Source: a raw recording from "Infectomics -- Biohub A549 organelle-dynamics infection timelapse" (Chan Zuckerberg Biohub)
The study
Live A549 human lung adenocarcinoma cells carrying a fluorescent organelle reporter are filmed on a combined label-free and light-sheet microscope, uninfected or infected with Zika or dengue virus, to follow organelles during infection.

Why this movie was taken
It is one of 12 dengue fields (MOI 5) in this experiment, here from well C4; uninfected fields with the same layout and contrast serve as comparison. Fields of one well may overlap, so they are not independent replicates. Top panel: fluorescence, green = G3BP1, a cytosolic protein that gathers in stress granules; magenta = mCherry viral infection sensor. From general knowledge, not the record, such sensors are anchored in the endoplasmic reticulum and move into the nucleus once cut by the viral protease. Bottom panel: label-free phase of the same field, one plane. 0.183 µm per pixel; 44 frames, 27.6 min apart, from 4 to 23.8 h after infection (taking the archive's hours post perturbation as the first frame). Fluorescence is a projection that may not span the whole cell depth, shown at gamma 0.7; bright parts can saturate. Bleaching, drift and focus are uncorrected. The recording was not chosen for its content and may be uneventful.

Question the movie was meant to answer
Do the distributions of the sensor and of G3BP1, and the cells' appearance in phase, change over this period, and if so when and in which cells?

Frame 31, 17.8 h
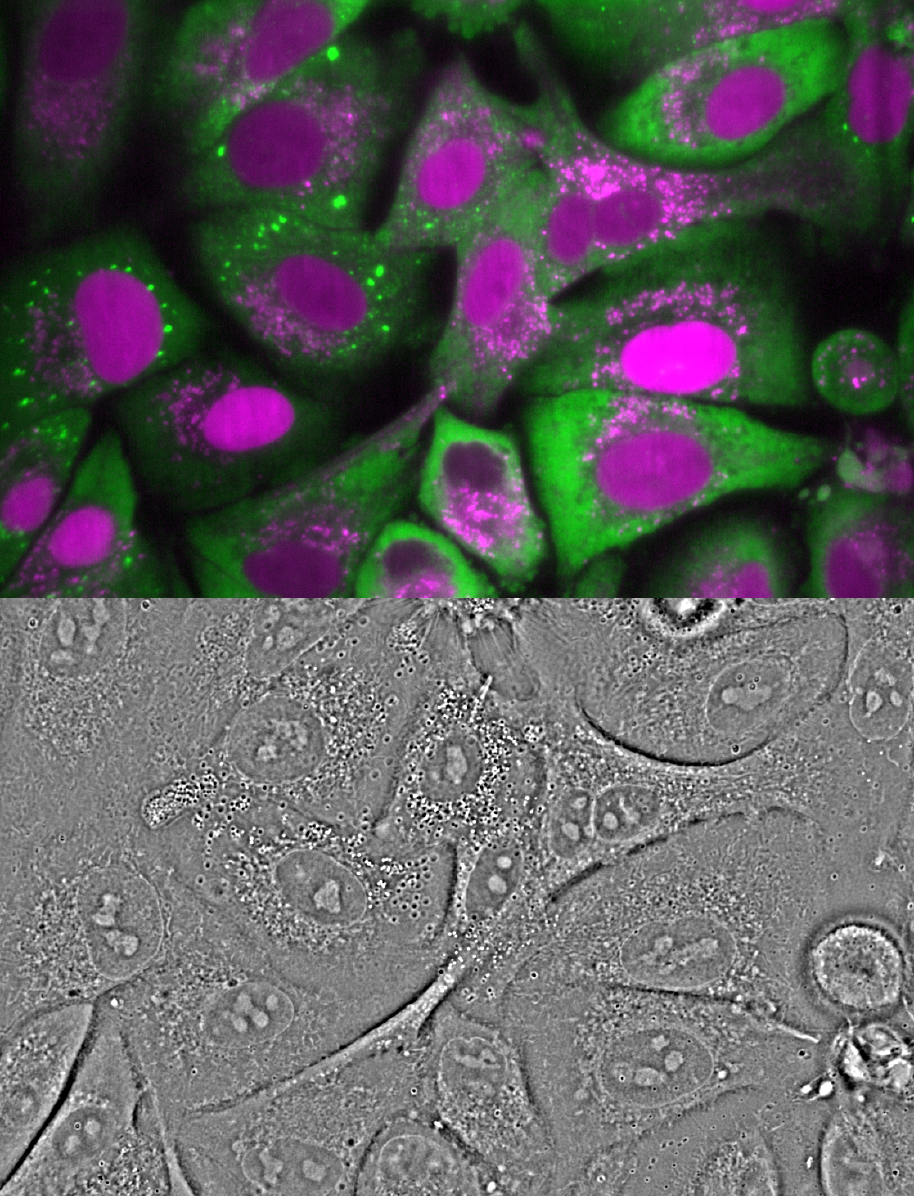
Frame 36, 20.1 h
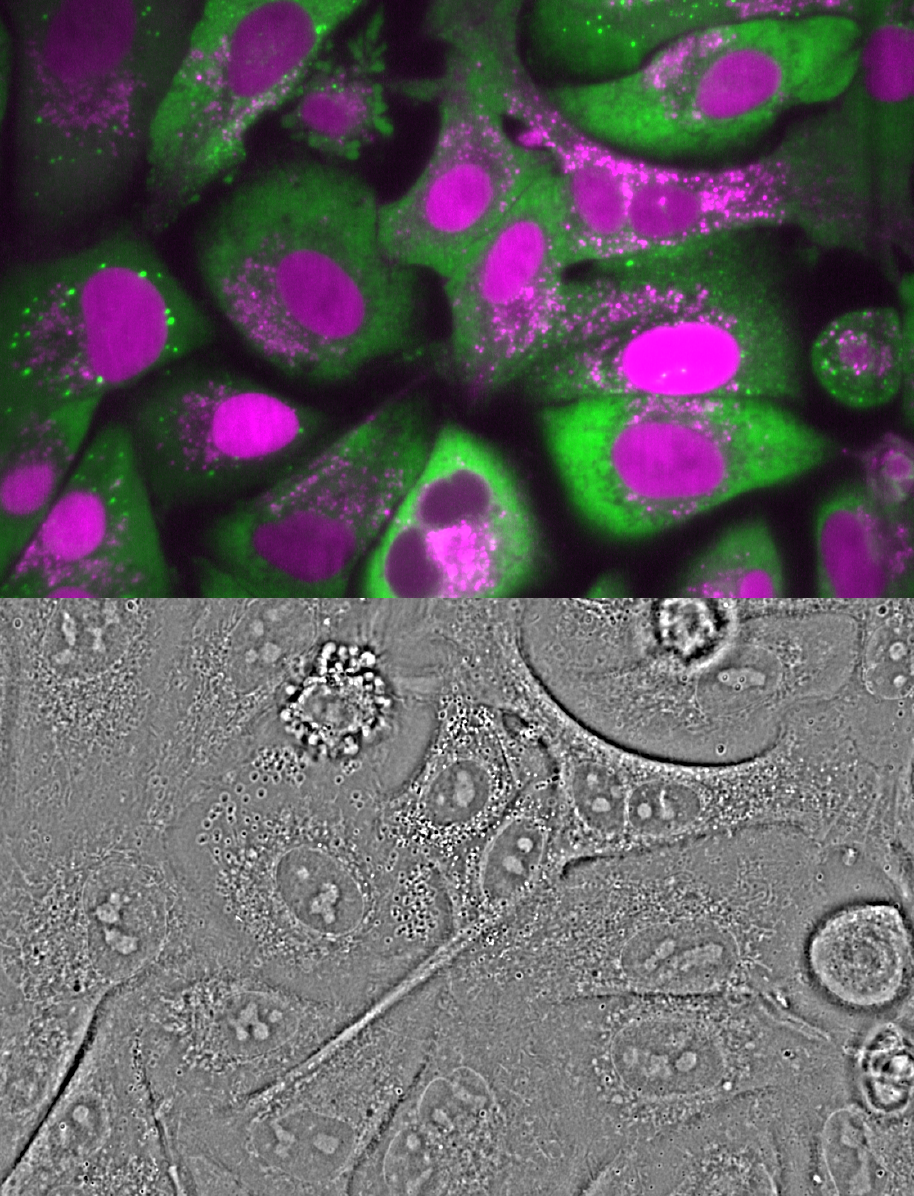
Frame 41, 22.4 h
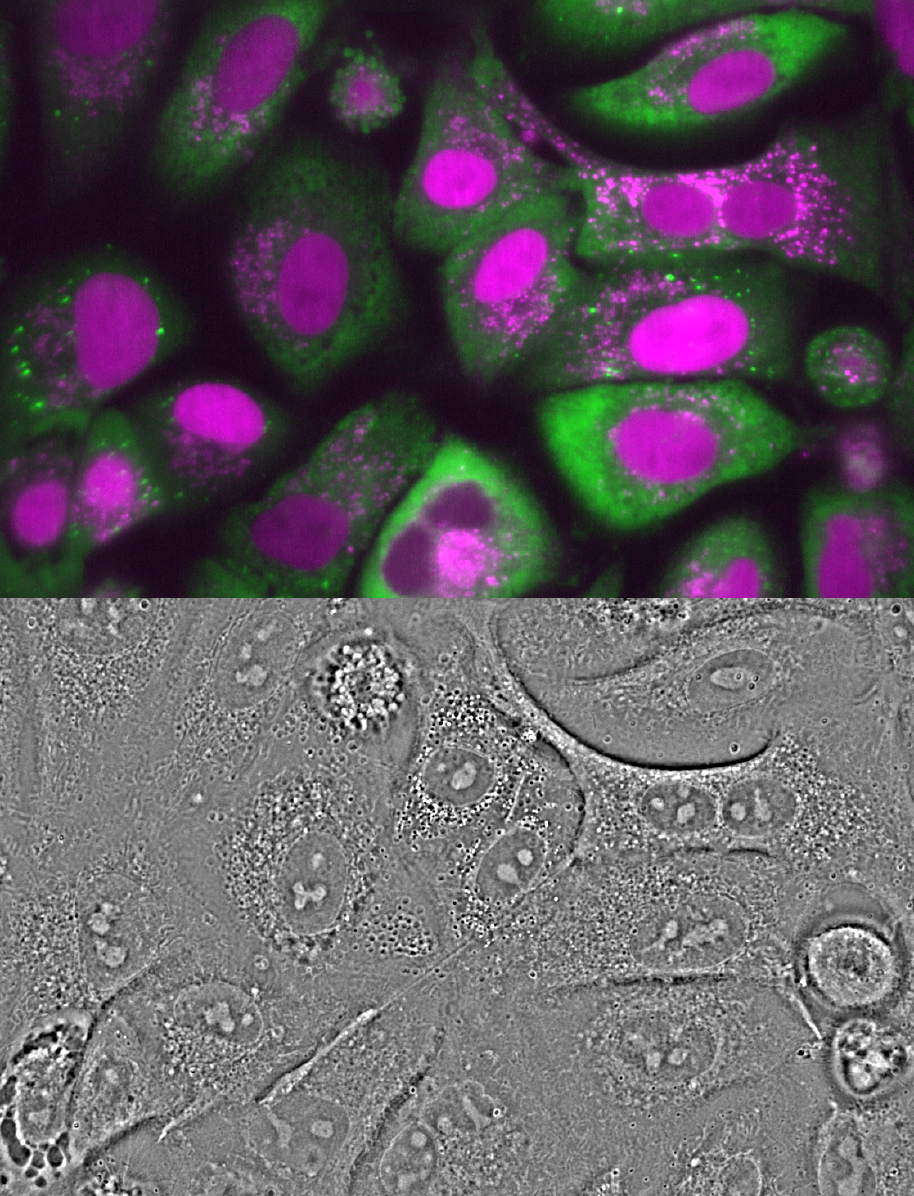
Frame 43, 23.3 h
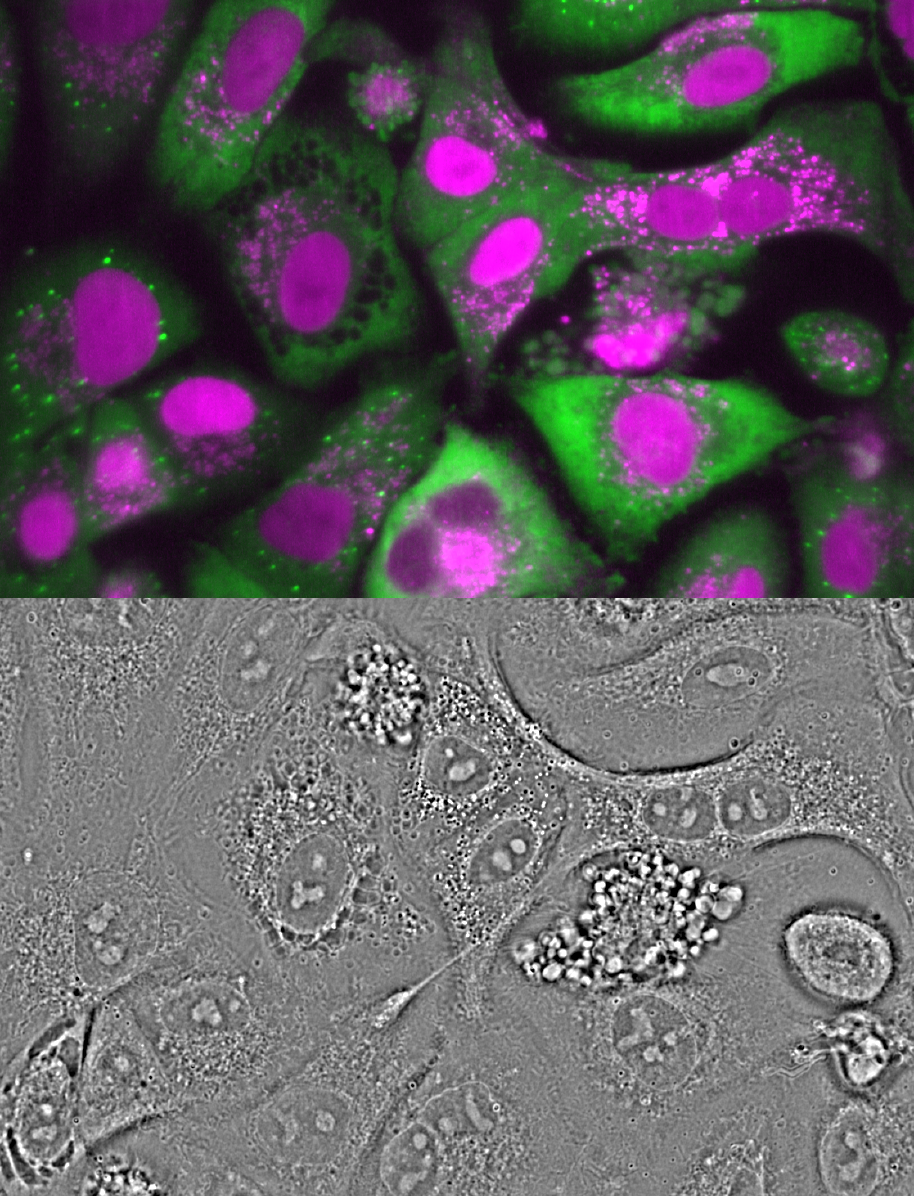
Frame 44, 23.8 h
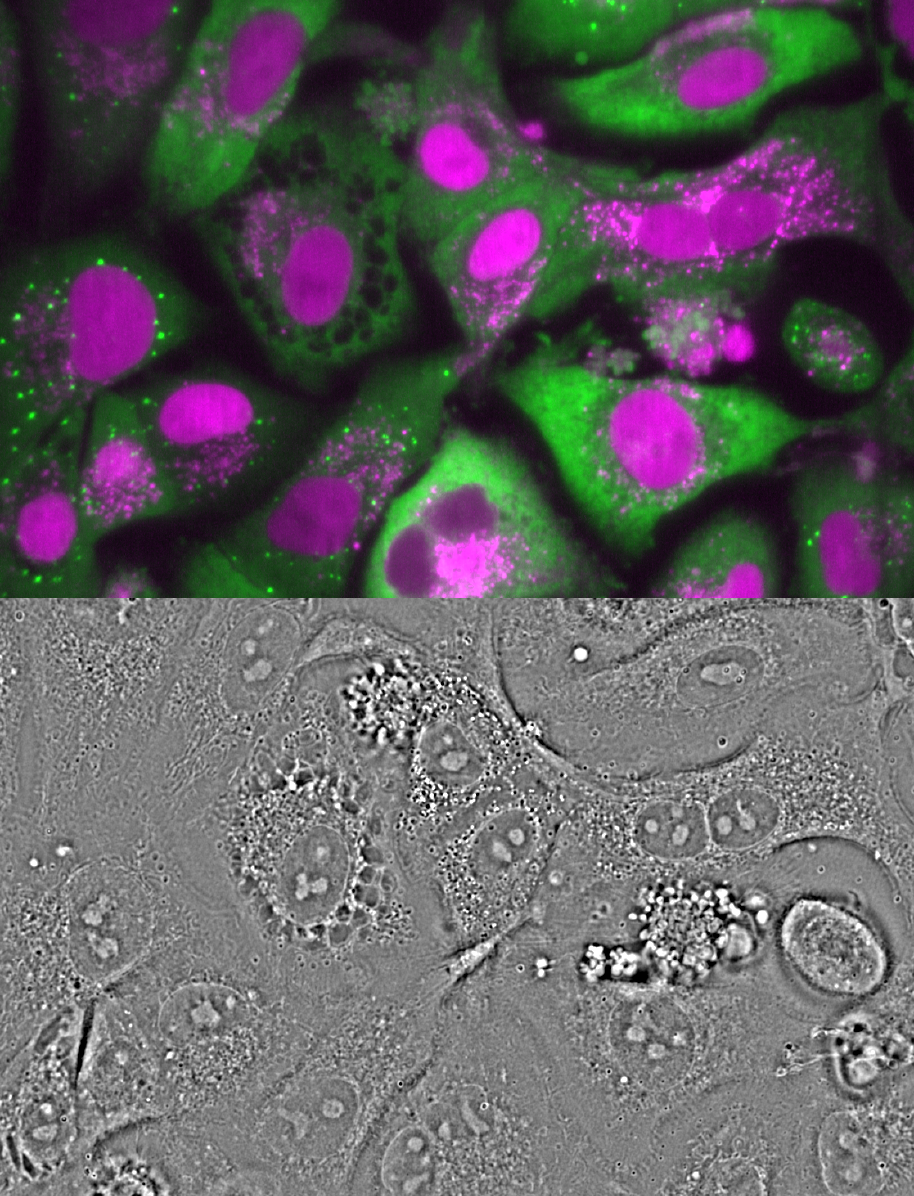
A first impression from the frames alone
Rapid peripheral vacuolation of a living cell after its granules clear. Seen: small holes at 22.4 h become a broad belt of large, rounded spaces excluding G3BP1 by 22.9-23.8 h, matched by a refractile rim in phase, while the nucleus and nucleoli stay intact. The cell had cleared stress granules by 19.7 h. Known: flaviviruses remodel the ER, and paraptosis-like death swells the ER. Inference: swollen ER, endosomes or macropinosomes, or merged lipid droplets. The delay after translation may have resumed would fit ER overload, but this is one cell.

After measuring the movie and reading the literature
Some dengue-infected cells fill with watery bubbles
About 21 to 23 hours after dengue infection, four cells in three of four infected fields filled within one to two hours with large bubble-like spaces while their nuclei stayed intact, which we did not see in two uninfected fields; what the spaces are, and what causes them, is untested.

What could not be tested comes first. No ER, endosome or lipid marker, translation readout or recording past 23.8 h exists, so compartment, cause and outcome are open. Control scoring was visual, unblinded and from one well.

The observation itself is real. A flat cell with nuclear sensor, whose G3BP1 granules were gone at 19.7 h, shows small G3BP1-free spots at 22.4 h and a broad belt of rounded spaces by 23.8 h. The empty fraction of its annulus rises from 0.04-0.08 to 0.30. Nucleus and nucleoli persist, and cytoplasm encloses the spaces.

The fluorescence is a projection that may miss part of the cell, and frame 41 is dim, so hole size and merging are uncertain. Projection or focus is unlikely to have made the belt, since phase, a separate single plane, shows it too and it grows over three further intervals. Time averaging or excerpting was not involved: all 44 frames were kept.

The appearance recurs in a lower-left main cell from about 21 h and in one cell each of C2_000000 and C4_001000 near 22-23 h: 4 cells in 3 of 4 dengue fields. C4_002000 showed none, nor did two uninfected fields. Measurement support is uneven. The C2 cell rises late but had equally high values earlier, the C4_001000 cell is flat, one uninfected cell briefly reached 0.21, and other detectors failed.

All 4 of 4 vacuolated cells had an earlier granule episode. Yet at least four other cells cleared granules and stayed smooth, and foci near the lower-left cell make its clearance uncertain. Lags vary from about one to more than seven hours, while onset clusters at 21-23 h. That favours a late stage of infection, or a shared late cue, over a fixed delay after translation resumes. ER overload is conjecture.

Dilated ER is the leading guess because Zika causes paraptosis-like vacuolation in myoblasts (PMC7508361). Endosomal or lysosomal swelling is a close rival. In A549 cells, dengue raises eIF2alpha phosphorylation after 12 h with a 24 h peak (PMC10653888), consistent with granules forming in this window. No paper accompanies the data.

This is a new case of a known kind. Blind scoring of all 12 dengue and 12 uninfected fields, with lumen markers and later times, would decide whether infection, granule history or neither predicts the vacuoles.

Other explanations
Endosomal, lysosomal or macropinosomal swelling: about 33%. For: rounded, rapidly enlarging, apparently merging spaces. Against: nothing decisive.

Merged lipid droplets: about 4%. Against: droplets remain visible as separate small refractile dots beside the larger spaces. Phase sign alone does not exclude them.

Shared late disturbance (osmotic, medium, stage; two C4 fields are blank at frame 40): about 10%. For: onset clusters at 21-23 h in two wells. Against: few cells respond, one began at frames 38-39, and neither uninfected movie responds.

Contact with a dying neighbour: about 2% as sole cause. The target's upper neighbour died at frame 35 and the C2 cell touched two dying cells; not tested.

Gaps, blebs, projection or focus: about 1%. The spaces are enclosed by G3BP1-positive cytoplasm and match in the separate phase channel.

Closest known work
Nearest opened: PMC7508361 (passages). Zika in human myoblasts gives caspase-independent, paraptosis-like cytoplasmic vacuolation, with ER changes by EM at 48 h. Same: flavivirus, vacuoles. Differs: Zika, myoblasts, fixed time points, no stress-granule history in the passages read. Left as new: live timing in dengue-infected A549 cells and each cell's earlier granule history.

PMC10653888 (passages opened): in A549, DENV4 and ZIKV raise PKR-dependent eIF2alpha phosphorylation after 12 h, peaking at 24 h. My find for vacuoles returned no passage on them.

PMC5470047 (Monel et al. 2017; not opened, title seen as a reference): Zika massive vacuolization and paraptosis-like death. Whether it tested dengue was not checked.

PMC9555206 (abstract only): Zika-induced vacuoles in neural progenitors.

PMC8857493 (abstract opening only): flaviviruses recruit VCP-NPL4 to disassemble stress granules.

PMC8121593 (abstract only): dengue vacuolates monocytes in whole blood without further replication.

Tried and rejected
Three automatic hole counters failed the positive check: cell gaps swamped them or they did not pick out the vacuolated cells reliably. Their similar counts in controls are not evidence either way. The region measure was contaminated by nuclei and gaps and showed no rise in the target. The nucleus-anchored measure shows the rise in the target and C2 cells but not in the C4_001000 cell, and one uninfected cell reached 0.21; it supports a within-cell time course only. A dark-spaced cell at the upper right edge of the main movie (frames 42-44) was left unscored because its spaces may be gaps. My earlier use of negative phase as near-proof of dilute contents was withdrawn: a granular neighbour shows it too.

